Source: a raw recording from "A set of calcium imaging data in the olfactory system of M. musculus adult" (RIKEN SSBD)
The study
In vivo two-photon GCaMP imaging of the adult mouse olfactory system, covering sensory neuron cell bodies, their axon terminals in glomeruli, and mitral/tufted cell dendrites and cell bodies. The experiments compare activity during nasal airflow (natural breathing, artificial sniffing or continuous flow) and during odors at several dilutions.

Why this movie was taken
It is one recording of that collection, showing mitral/tufted cell dendrites in olfactory bulb glomeruli with GCaMP6f (brighter when calcium rises). The mouse is inferred to be awake, resting in a body tube. The odor, amyl acetate 1:200, is inferred from the file label. Stimulus times are unknown and there is no breathing trace. Narrow strips were scanned fast (about 28 Hz) to follow single sniff cycles. Both panels show the same 406 x 24 µm strip (0.66 µm per displayed pixel). Top: lightly smoothed fluorescence, fixed contrast. Bottom: blurred dF/F against the mean of 19-23 s: black no change, red +30%, yellow +80%, white +150% or more, blue -25%, cyan -50%. Frames are 0.036 s apart, 19.0 to 38.9 s of a 600 s recording. The excerpt was chosen by mean brightness, not by a known stimulus time. Motion and bleaching are uncorrected, so tissue movement can mimic signal.

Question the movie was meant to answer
Does calcium signal in these dendrites change over time with airflow or odor, and if so when, where along the strip and with what rhythm?

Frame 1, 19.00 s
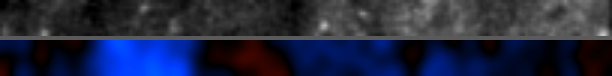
The strip crosses the glomerular layer of the olfactory bulb, where mitral and tufted cells spread their apical dendrites into tufts. In each glomerulus, these tufts receive glutamate from sensory axons that share one odorant receptor, while periglomerular and short-axon cells shape that input through inhibition. Inhaled air drives the sensory neurons both chemically and, as other work shows, mechanically, so dendritic calcium can follow single sniffs even without added odor. GCaMP6f reports that calcium, though its decay over a few hundred milliseconds would blur fast breathing. The experiment asks whether airflow and odor, probably amyl acetate, change its level or rhythm differently among glomeruli.

At this moment the dendrites look quiet. Resting fluorescence is dim and grainy with a few bright puncta, probably dendrite cross-sections, and one half of the strip is brighter, which may reflect denser tufts or stronger expression. One stretch about 70 µm long, plausibly a single glomerulus, sits roughly 25% below its 19-23 s mean, while its neighbour is slightly above. Because that mean includes any activity in those four seconds, the low stretch is probably between calcium rises rather than actively inhibited. A single frame cannot exclude noise or tissue movement, nor show a rhythm.

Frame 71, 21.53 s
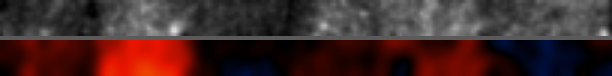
One glomerulus is now active in separate bursts that recur about every 0.7 s. Across the roughly 60 µm stretch that was low, dendritic calcium peaks about 30% above its mean at 19.25 s and weakly at 19.94 s, then at 45% and 60% in a doublet at 20.62 and 20.91 s, and it is near another peak now. Most bursts climb within about 0.1 s and halve in about 0.14 s, the sawtooth expected when brief synaptic drive is reported by GCaMP6f. Between them calcium sinks to about 20% below the mean, which supports the earlier reading of a gap between rises.

The whole tuft region rises together and stops at sharp borders, as expected if sister mitral and tufted cells share one sensory input; known gap junctions and glutamate spillover could help synchronise them. The tissue stays in place to within about 0.2 µm, so sideways movement is an unlikely cause. A second stretch, 15-20% below its mean at 19.5-19.8 s, then follows the later bursts at 10-20%, probably a more weakly driven glomerulus. A cadence near 1.5 Hz resembles slow breathing in awake, head-fixed mice, whose sniff rates cluster near 1.25 and 3.15 Hz (PMC3610170). Sniff-locked input is therefore likely, but without a breathing trace neither airflow nor odor can be assigned.

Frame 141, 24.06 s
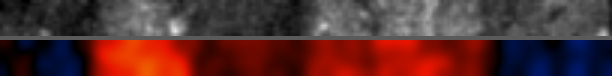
The first glomerulus keeps bursting on its slow cadence, and a second, wider dendritic region joins most of its bursts more weakly. In the first, GCaMP6f signal crests at 21.56, 22.36, 22.97, 23.66 and 24.06 s, each time 20-35% above its mean, and falls to 10-20% below between most of them. Four intervals of 0.8, 0.6, 0.7 and 0.4 s suit a breathing rhythm with an occasional faster cycle better than random firing. The second region crests with the first, most clearly at 22.97 s (about 30%) and 24.06 s (about 20%), which suggests shared timing, probably sniff-driven, with different input strength.

The far-end dendrites drift by only about 10% and tend to be slightly higher when the first glomerulus is low. Lateral inhibition through periglomerular or short-axon cells, or a different sniff phase, could explain this. However, these small changes also follow tissue shifts of a fraction of a micrometre, so they are weak evidence for opposed activity. The same shifts do not follow the first glomerulus's bursts, so focal movement is a poor explanation for those. No odor onset can be fixed here.

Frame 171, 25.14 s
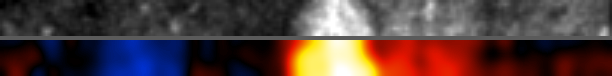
A new glomerulus fires the strongest response so far. Across a stretch about 55 µm wide, GCaMP6f goes from near its mean at 25.07 s to more than 100% above by 25.14 s, with its core near 150%. Nearly all of the step falls within 0.04 s, which suggests that many sister dendrites were driven together. The tissue begins to shift by 0.5-1 µm from about 25.03 s, so the animal may have moved or changed its breathing, but so small a displacement cannot double the signal in one glomerulus while leaving those around it unchanged. Synchronous sensory glutamate release, probably amplified by dendritic calcium entry and external tufted cell bursts, would fit. Odor arriving with a sniff is plausible, but one burst cannot establish it.

Its neighbour toward the far end rises only about 25%, so the "second, wider region" of my last note is probably two glomeruli; they had already parted at 24.24 s.

The first glomerulus bursts almost alone at 24.71 s, to about 45%, on its usual cadence, which weakens the case for timing shared with its neighbours. It is low again by 24.96 s, before the new burst, so that burst did not start its low phase. Falls of this speed are within reach of GCaMP6f after a brief input.

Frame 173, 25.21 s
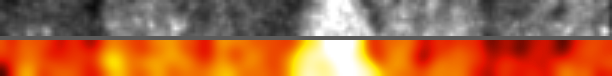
Calcium now rises along almost the whole strip, only 0.04-0.07 s after the strongly driven glomerulus jumped. That glomerulus stays near its peak and brightens slightly, while the first glomerulus swings from about 15% below its mean to nearly 60% above within 0.07 s, most of it in the last 0.04 s. Its sharp edge reappears against the dimmer tissue beside it, so this is probably a local dendritic response. The staggered onsets would suit one sniff reaching glomeruli with different input strength and latency; in other work, input latency after an inhalation is specific to both glomerulus and odor (PMC6597857). Odor arrival would also fit, and neither can be assigned.

The far-end dendrites also climb, to about 35% above their mean, which further weakens my suggestion that they oppose the first glomerulus.

The tissue itself shifts by about 1 µm during this rise, and the dim tissue between the first and strongly driven glomeruli climbs by about 50%. Focal movement or out-of-focus neuropil light may therefore add to the spread. The uneven size of the rise argues against a simple gain change.

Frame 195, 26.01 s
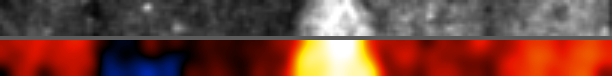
The strongly driven glomerulus now holds its calcium high for the whole 0.8 s, at least 100-130% above its mean, while the rest of the strip fires two successive bursts. The first glomerulus and the dim tissue beside it peak at 25.25-25.28 s, near 85% and 75%. The dim tissue then settles near 20%, while the first glomerulus bursts again at 25.72 s, to nearly 50%, and ends close to its mean. Dendrites at both ends make only a small first rise, to 35-45%, and a much larger second one at 25.68 s, to about 80% at one end and 110% at the far end.

The shared rise at 25.21 s was therefore the first of two bursts that arrive nearly together but weigh differently on each glomerulus. The far end's dip near 25.36 s falls between its own two bursts and is no evidence that it opposes the first glomerulus. Successive sniffs recruiting glomeruli to different degrees would fit. The plateau suggests sustained or repeated input outlasting GCaMP6f's decay, which makes odor more plausible but unproven.

The tissue has moved by about 2 µm, and one punctum in the first glomerulus sharpens as its surroundings dim, so focal movement may deepen that fall. The strong glomerulus keeps its shape, making movement a poor explanation for its plateau.

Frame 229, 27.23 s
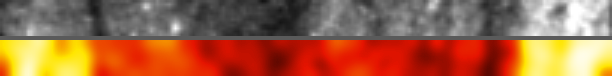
The response is moving from one glomerulus to others. In the strongly driven glomerulus, GCaMP6f falls from about 130% to 75% above its mean by 26.22 s, holds there until 26.62 s, then sinks to roughly 30%. That shelf suggests some input persisted before sensory drive waned or inhibition grew. Receptor adaptation and presynaptic inhibition of sensory axons are known candidates, but neither is tested here.

The far-end dendrites stay active as repeated bursts, cresting at 26.15, 26.69 and 26.91 s and again now, each about 100% above their mean with falls to as little as 40% in between. At the opposite end, dendrites drop to near their mean at 26.62 s, then jump to about 95%, mostly in the last 0.2 s. Twice the three outer regions crest in the same order: far end, then opposite end about 0.04 s later, then the first glomerulus after another 0.04 s (26.15-26.22 and 26.91-26.98 s). A shared sniff reaching each glomerulus at its own latency would explain this; stimulus timing remains unknown.

The first glomerulus dips to about 20% below its mean at 26.62 s, but its puncta fade while another appears nearby and the tissue has shifted about 1 µm, so focal movement probably contributes. It then rises with both ends to about 40%.

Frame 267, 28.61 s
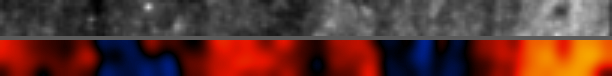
The response winds down at one end, while the far end keeps bursting. Opposite-end dendrites lose calcium over about a second, from nearly 100% above their mean through a rebound to about 70% at 27.63 s, to 35% by 27.92 s and near 15% now. That decline is slower than GCaMP6f decay alone would usually give, so their input probably tapered rather than stopped.

The far-end dendrites swing instead, falling to about 20-30% near 27.5 s, then cresting at 27.77, 28.10 and 28.42 s, 80-100% above their mean, before easing to about 50% now. Crests about 0.33 s apart suit sniff-locked input at roughly 3 Hz, close to the faster of the two sniff rates common in awake, head-fixed mice (PMC3610170). At the 27.5 s dip the tissue also jumps by more than a micrometre, so focal movement probably exaggerates that one.

The first glomerulus bursts to about 70% at 27.31 s and weakly at 27.67 s, then sinks to about 15% below its mean by 28.39 s. The central dendrites and the strongly driven glomerulus beside them rise to 35-40% at that moment. Waning drive, lateral inhibition or different sniff phases could explain this. A thin process also comes into view centrally, so movement may add to that rise.

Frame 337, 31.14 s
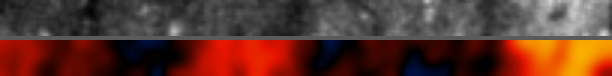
The far-end dendrites sustain their response as a steady train of bursts, and the central dendrites join with a slower build-up. GCaMP6f at the far end averages about 70% above its mean throughout and crests at 28.89, 29.11, 29.51, 29.94, 30.30, 30.59 and 30.95 s, mostly near 90-110%, with falls to 40-60% in between. Intervals of mostly 0.3-0.4 s, near 2.7 Hz, suggest repeated sensory input, probably once per sniff, that renews calcium before it has cleared. The central stretch rises from about 20% at 29.04 s to 50% at 30.0-30.3 s, within sharp borders. It is probably another glomerulus, rather than the dim tissue I called it.

The first glomerulus rides the same rhythm at low amplitude, cresting at 15-40% about 0.07-0.1 s after each far-end crest from 29.11 to 30.59 s, and sinking to its mean or 10% below between them. The opposite end follows by about 0.04 s. A constant order of this kind favours one shared sniff with glomerulus-specific latency over lateral inhibition between these regions.

The tissue moves by 1-2 µm after 30.5 s and one punctum sharpens while its surroundings are dim, so focal shifts may change the size of some swings. Averaged over the far-end bursts, however, the tissue shows almost no repeated sideways displacement.

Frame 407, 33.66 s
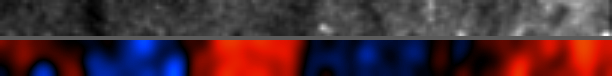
The far-end dendrites keep bursting while the central glomerulus grows stronger. Far-end GCaMP6f crests between 65 and 110% above its mean, at 31.67, 31.96, 32.22, 32.54, 32.97 and 33.48 s among others, so its drive persists. The low value at 33.66 s is a trough that coincides with a brief tissue jump. Central calcium rises from about 30% to an average near 45%, within sharp borders, with its tallest crests, about 70%, at 32.54 and 33.48 s in step with the far end. Opposite-end dendrites add a separate transient, from near their mean at 31.57 s to about 70% at 32.22 s, declining to near baseline by 33.66 s. The strongly driven glomerulus stays near its mean apart from a small rise at 33.48 s, so whatever sustains its neighbours no longer drives it.

The first glomerulus fires small bursts, 10-30% above its mean, at 31.42, 31.75, 32.00, 32.25 and 33.08 s. Around 32.4-32.5 and 33.2-33.5 s an oblique process in the strongly driven glomerulus replaces the punctum seen at 31.57 and 33.66 s, so the tissue visits two planes. The first glomerulus is low in both, so plane alone does not set its calcium. The central plateau also survives both, supporting real calcium there, although the two tallest crests fall in the shifted plane and may be exaggerated.

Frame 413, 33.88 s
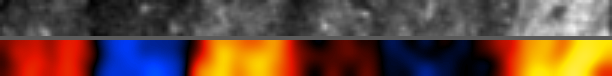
The next burst of the ongoing train recruits three separate dendritic regions within about 0.2 s. Central and far-end dendrites climb together, from about 30% to 60% and from 25% to 75% above their means respectively, about 0.4 s after their last shared crest. Opposite-end dendrites lag by roughly 0.1 s, reaching about 25%, mostly in the last 0.07 s. Near-synchronous onset in glomeruli separated by quieter tissue suits a shared sniff, with the lag reflecting weaker or later sensory drive, though no breathing trace can confirm this.

The first glomerulus, between the opposite end and the centre, stays about 15-20% below its mean, with sharp borders, so the drive is selective. Lateral inhibition could hold it down, but it was already low, so absent or later input is enough.

The tissue settles back from a brief jump by 33.74 s, when several puncta come into view, so movement may contribute at first. The puncta then hold their places, as does the dark far-end profile, while calcium keeps climbing, making movement a poor explanation for the later rise.

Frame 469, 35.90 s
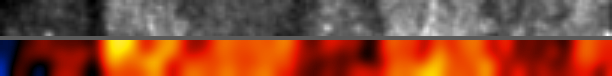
The response passes between glomeruli again. Opposite-end dendrites crest first at about 55% at 33.99 s, then climb to about 120% over their mean at 34.42 s and decline to about 10%. Their first burst was thus weaker than those of the centre and far end, and the next was much stronger. Central and far-end dendrites crest together once more at 35.07 s, at 80% and 95%; the far end then fades to about 25%, while the centre stays near 45-60%.

Between 35.22 and 35.47 s, the first glomerulus jumps from near its mean to nearly 90%, and the neighbour on the far-end side of the 25 s burst glomerulus rises with it to about 60%. Both stay near 50% at 35.90 s, while the burst glomerulus itself, lying between the centre and that neighbour, remains within about 20% of its mean. This pair has crested together since the weak bursts before 25 s, so they may share odor or airflow sensitivity, or a similar latency.

Sharp borders favour real calcium entry in the pair's rise. The tissue jumps by 3-4 µm near 34.6 and 35.8 s, however, so brief changes at those moments are unreliable, and the blurred dark profile at the far end suggests that focal movement adds to its fade.

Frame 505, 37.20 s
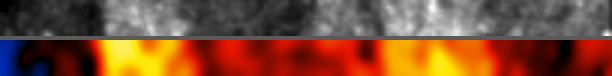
The first glomerulus and the neighbour beyond the burst glomerulus again move as a pair, now in faster bursts. From about 50% above their means they crest at 36.01 s (67% and 59%), sink to near their means by 36.34 s, then crest together at 36.48, 36.66, 36.91 and 37.20 s, growing to about 75% and 60%. The last crests are 0.2-0.3 s apart, near 4 Hz, within the 2-12 Hz range of active sniffing in awake mice (PMC7378796). The two rise and fall within one 0.04 s frame of each other, so a shared sensory drive or a common latency is likely. The central glomerulus holds near 40-60% through the 36.34 s dip, easing to about 20% only at the end, so its input is probably separate. The burst glomerulus, weak at first, settles near 30%.

The far-end dark profile and several puncta are sharper at the pair's low point than at some crests, so focal movement may scale individual bursts. Yet the pair's swings do not follow the measured tissue position, and the central and intervening tissue does not swing with them. Movement is therefore a poor explanation for most of the rhythm, and the falls are within GCaMP6f's reach.

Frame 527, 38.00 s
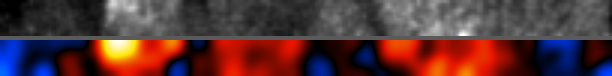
The first glomerulus and its partner beyond the burst glomerulus keep firing paired bursts, then begin to weaken. They crest at 37.42 s, at about 85% and 70% above their means, at 37.67 s (65% and 60%) and at 37.92 s (57% and 38%), with falls to 30-45% in between. Bursts 0.25 s apart, matched in both glomeruli, suit continued fast sniffing. The falling crests suggest that drive is waning; from 37.46 to 37.74 s the same puncta and the upright process in the partner are in view, so focal plane alone cannot explain the decline there.

The absolute levels are less trustworthy at 37.60 and 38.00 s. The tissue is displaced by several micrometres, those landmarks vanish and a different bright spot appears in the partner. In the first glomerulus, most of the tuft drops while one edge reaches about 150%. Tissue moving out of the imaged plane probably explains much of that split better than sister dendrites suddenly diverging. The shared timing is firmer than the amplitudes, because the 37.42 and 37.67 s crests do not fall at the moments of greatest displacement.

The central dendrites ease to 15-30%, so their input is weaker but probably continues; their brief peak at 37.85 s, near 40%, also falls in poorly aligned frames and may be partly focal.

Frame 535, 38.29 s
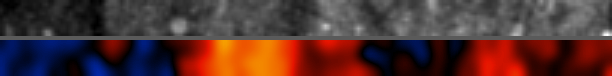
The first glomerulus loses its raised calcium, while the central dendrites rise again. Most of its tuft sinks from 30-40% above its mean to around or slightly below it by 38.14 s. Its bright edge fades more gradually, from about 150% to 60% by 38.18 s. The bright spot in its partner beyond the burst glomerulus remains in place over this period while the tissue stays displaced, so waning sensory drive and calcium clearance after the last burst probably contribute, though the spot also dims and focal drift is not excluded. The partner falls with it, from about 30% to near its mean, one half going below while its far-end side stays near 30-40%.

Between 38.18 and 38.25 s, the tissue returns by several micrometres: that spot disappears, a round profile at the border of the first glomerulus and other puncta come into view, and the dark far-end profile sharpens. The central rise from about 25% to nearly 40% coincides with this focal change and is therefore suspect. Its further climb to about 50% by 38.29 s, with those landmarks steady, may be renewed input.

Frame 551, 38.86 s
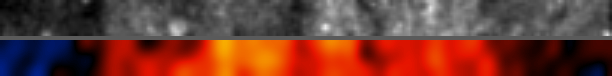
The first glomerulus and its partner beyond the burst glomerulus fire a brief paired transient, then begin another, with the central dendrites leading both times. By 38.39 s the first glomerulus jumps from near its mean to about 50% above, while the partner goes from near its mean to about 35%. Both are back near or below their means by 38.57-38.68 s, then rise again to roughly 20% and 30% by 38.86 s. Central calcium is already near 50% before the first rise, dips to about 30% near 38.5 s and recovers to 55% by 38.76 s, ahead of the second.

Two rises about 0.5 s apart would suit successive sniffs reaching glomeruli at different latencies, at a slower pace than the bursts before 38 s. The round profile and upright process stay in view throughout and the tissue is steady, so this is good evidence for shared drive. Still, a punctum appears beside the round profile at 38.39 s and the far end dips, so focal movement may add to it. Opposite-end dendrites stay slightly below their mean, so the drive is selective.

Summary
Sensory axons sharing one odorant receptor drive mitral and tufted tufts in each glomerulus, while local interneurons shape that input. GCaMP6f reports dendritic calcium. From 19 to 25 s, mainly the first glomerulus fired, in bursts about 0.65 s apart. At 25.14 s a 55 µm glomerulus jumped to more than 100% above its mean, its core near 150%, and by 25.21 s the whole strip rose. That glomerulus stayed high for about a second and was near 30% by 27 s. The far end then fired bursts averaging about 70% above its mean until 34 s, and the central glomerulus, between the first and burst glomeruli, built up from 28 s to about 60% at 35 s. Opposite-end dendrites peaked near 27.3 s (about 100%) and 34.4 s (120%). From 35.2 s the first glomerulus and a partner beyond the burst glomerulus fired paired bursts, while the far end faded.

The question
Yes for change and place; partly for rhythm. Calcium changes over time and by glomerulus, with sharp borders. Before 25 s the tissue is steady to within about 0.2 µm, so the early bursts are real activity.

A rhythm is present and quickens. Median burst intervals are 0.65 s in the first glomerulus before 25 s (about 1.5 Hz), 0.36 s at the far end from 25.5 to 34 s (about 2.8 Hz) and 0.25 s in the paired glomeruli after 35.3 s (about 4 Hz). The trains are irregular, and the last is the least certain. The slower two resemble the 1.25 and 3.15 Hz sniff modes of awake, head-fixed mice (PMC3610170), so breathing is the likely pacemaker. Without breathing or odor times, this remains inference and no change can be assigned to airflow or amyl acetate. The tissue starts to shift about 0.1 s before the 25.14 s burst, so a movement or sniffing bout may have begun then. Jumps of several micrometres near 34.6, 35.8, 37.6 and 38.0 s make amplitudes there unreliable.

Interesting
1. The burst glomerulus is weak at 35.4-35.9 s while both flanks are active. Its sensory input may have ended or adapted, or neighbours may inhibit it. The selectivity is fairly sure, the mechanism a guess. Imaging sensory terminals and dendrites together, with GABA receptors blocked, would separate these.

2. Central dendrites hold raised calcium from about 29 to 37 s, through two apparent focal planes. Repeated sniff input or persistent external tufted cell bursting could sustain them. I am moderately sure the plateau is real. Repeated odor trials with a breathing sensor and a red structural reference would test it; glutamate imaging would show whether input persists.

3. During the 25.5-34 s train, opposite-end dendrites crest on average about 0.04 s after the far end and the first glomerulus about 0.07-0.1 s after it, while the tissue shows almost no repeated sideways displacement. Each glomerulus may thus have its own latency within a sniff, through receptor affinity or feedforward inhibition. I am moderately confident of the order and unsure of the cause. Sniff-aligned averages across odor dilutions and clean-air trials would test it.

